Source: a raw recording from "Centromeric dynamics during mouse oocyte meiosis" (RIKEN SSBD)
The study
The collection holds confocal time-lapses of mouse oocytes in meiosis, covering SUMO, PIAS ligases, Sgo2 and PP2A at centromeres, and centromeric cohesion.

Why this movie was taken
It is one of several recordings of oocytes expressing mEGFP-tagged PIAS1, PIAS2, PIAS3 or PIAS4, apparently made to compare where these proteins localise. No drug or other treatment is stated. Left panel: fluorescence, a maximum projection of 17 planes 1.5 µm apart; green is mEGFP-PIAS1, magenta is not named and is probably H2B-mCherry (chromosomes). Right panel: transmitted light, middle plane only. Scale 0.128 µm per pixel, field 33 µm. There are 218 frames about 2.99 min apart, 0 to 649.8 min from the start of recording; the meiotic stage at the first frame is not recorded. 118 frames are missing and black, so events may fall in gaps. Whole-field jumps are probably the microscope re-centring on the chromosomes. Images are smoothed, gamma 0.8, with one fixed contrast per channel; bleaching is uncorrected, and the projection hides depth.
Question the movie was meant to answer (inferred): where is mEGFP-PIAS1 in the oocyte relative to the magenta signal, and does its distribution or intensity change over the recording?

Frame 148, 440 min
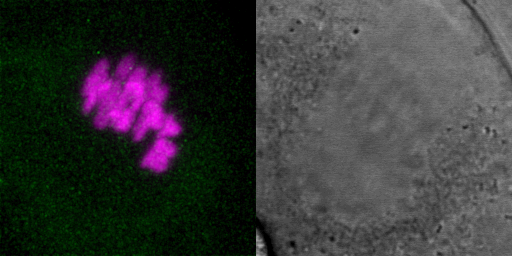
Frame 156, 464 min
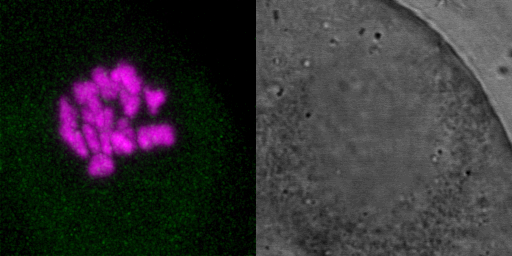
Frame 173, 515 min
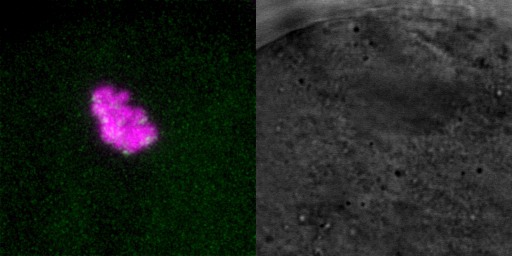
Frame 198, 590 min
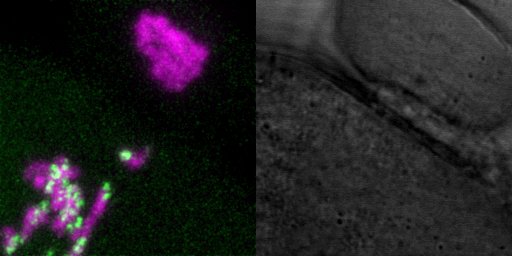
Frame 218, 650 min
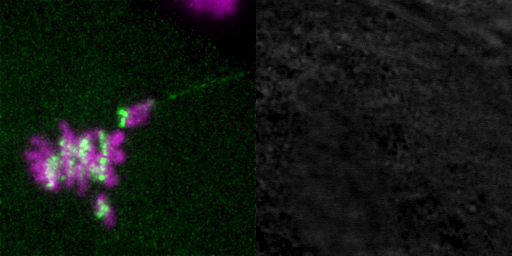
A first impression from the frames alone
Thin mEGFP-PIAS1 thread without chromatin marker leaves the arm tip of an outlying chromosome. Seen: a faint straight PIAS1-channel thread appears at 614 min, recurs in later frames and is about 10 µm long at 644-650 min. It starts at the arm tip, which carries a small PIAS1 spot, while the bright paired foci sit at the opposite end, facing the egg's chromosomes. Known: at anaphase I centromeres lead and arms trail, so a last link between homologues would leave from an arm tip toward the division site. Known from mitosis: ultrafine DNA bridges lack histone, and SUMO pathway factors act on topoisomerase II. Inference: the thread may be an unresolved DNA tether lasting more than two hours after homologue separation, with PIAS1 on it. Against this, it heads to the cortex beside the visible polar-body chromatin rather than straight to it, so a microtubule bundle or midbody-linked fibre is also possible.

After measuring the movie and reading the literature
Thin PIAS1 line near one egg chromosome's tip
In one mouse egg (1 of the 3 comparable PIAS1 recordings, 1 event), roughly two hours after the first division, a thin line carrying tagged PIAS1 and no detectable chromatin marker runs from about the tip of one chromosome toward the egg surface beside the polar body; whether it is DNA, microtubules or something else was not tested.

No test that would identify this line can be run on these files: there is no DNA dye, PICH, tubulin, drug or single-plane image. What follows is one line, by one chromosome, in one oocyte.

The egg has finished its first division and PIAS1 is bright at centromeres. In the last three frames one chromosome lies apart on the polar-body side, its arm tip outward. From about that tip a thin PIAS1-channel line runs to the edge of the egg cytoplasm. It is found in 7 of 8 surviving frames between f206 and f218, scoring 8.0-12.7 against 5.1-6.7 in f188-205 and f207. The three faintest frames are not exceptional alone, and the nucleus and a cytoplasmic streak in this movie score as high. The line is 2.45-3.5 times brighter than cytoplasm and has no measurable chromatin marker. It reaches about 12.8 µm in projection at f218.

Maximum projection could have produced the apparent contact with the chromosome, and could turn an edge-on sheet into a line. It is unlikely to have invented the line itself. Contact looks continuous at f217 and f218, but f216 has a gap of 3-4 µm. Most frames between anaphase I and f206 are missing, so the onset and the chromosome's identity before f216 are inferred, and the apparent growth coincides with re-centring.

Two readings are close. A leftover tether from meiosis I (40%) fits the arm-tip position, the alignment within 10° in three frames, the spot at its base and the outlying position. Against it, the line points 39-45° away from visible polar-body chromatin in 6 of 6 frames, does not dim as it lengthens, and is absent at f198, 202, 205 and 207. A microtubule remnant (35%) fits direction and steady brightness. In L2, PIAS1 also marks a probable midbody for about 54 min. But no midbody was found in L6. Actin, membrane or aggregate takes 20%; artefact or something else 5%.

The line recurs in 0 of 5 other movies. Only L2 and L14 can speak to absence: synthetic lines as bright as the weakest real frames were recovered 34 of 36 times there. This does not show how rare it is.

The source paper was not found. The nearest opened paper describes telomere tethers in crane-fly meiosis I (PMC10435969); worm PIAS at the oocyte midzone (PMC5222697) is an equal precedent for the rival. What is left as new is a single unidentified PIAS1 line near an arm tip long after anaphase I. The observation stands; the DNA tether is a hypothesis.

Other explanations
1. Microtubule bundle or spindle remnant running to the midbody or cortex: about 35%. For: in L2 (1 of 5 other movies) the PIAS1 channel marks a compact body near the egg-polar body interface, peak 17-36 against local 3-6, f202-220, about 54 min. It is probably a midbody, which is inferred without tubulin. A bundle ending there would explain the direction, steady brightness and lack of histone. Against: no midbody was located in L6, no spindle fibres are visibly labelled, and the line begins near an arm tip and not a centromere.
2. Actin, membrane fold seen edge-on, cytoplasmic strand or fusion-protein aggregate: about 20%. For: L6 f72-73 has a short PIAS1-channel streak away from chromosomes. Against: the late line is longer and, in three frames, nearly aligned with a chromosome.
3. Noise, camera or display artefact as the source of the line: under 5%; it recurs in 7 of 8 frames and changes angle (35-38° to 17-19°).
Chance overlap in projection is not a separate cause: it could produce the apparent contact under rivals 1 and 2.

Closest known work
Nearest opened: PMC10435969 (searched passages), crane-fly spermatocytes. Structures extend between telomeres of separating chromosomes in anaphase I, argued to be neither microtubules nor ultrafine DNA bridges. Same: meiosis I, arm ends. Differs: insect male cells, during anaphase, expected on every chromosome pair, no PIAS or SUMO in the passages found. Left as new: a PIAS1-channel line near an arm tip about two hours after anaphase I in a mouse oocyte, one case, identity unknown.
PMC7276528 (opened, searched passages): ultrafine anaphase bridges in mitosis, some from telomeres, revealed by PICH; no PIAS hit.
PMC5222697 (opened, searched passages): C. elegans oocytes, the PIAS protein GEI-17 goes from mid-bivalent to spindle midzone and fades by late anaphase; KLP-19 forms thread-like structures off microtubule bundles when sumoylation is lost. This precedent for PIAS at the midzone favours rival 1 as much as a tether.
PMC13340505, PMC3338505, PMC6429393: abstracts only, not opened.

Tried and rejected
Pure noise, camera line or edge: rejected by recurrence and the line detector, though three faint frames are not exceptional alone. Red bleed-through: no red on the line. First detector run returned nothing and was rewritten. L14 detector hits at f213 and f218 (z 8.7, 10.2) lie at or next to chromatin-associated rods or blur with matching red, so were not counted; that is a judgement by eye. Stretch-thinning: no dilution with length, which goes against a passively stretched tether but does not decide, since PIAS1 may still load and the imaged volume changes. Midbody in L6 by transmitted light: not found.

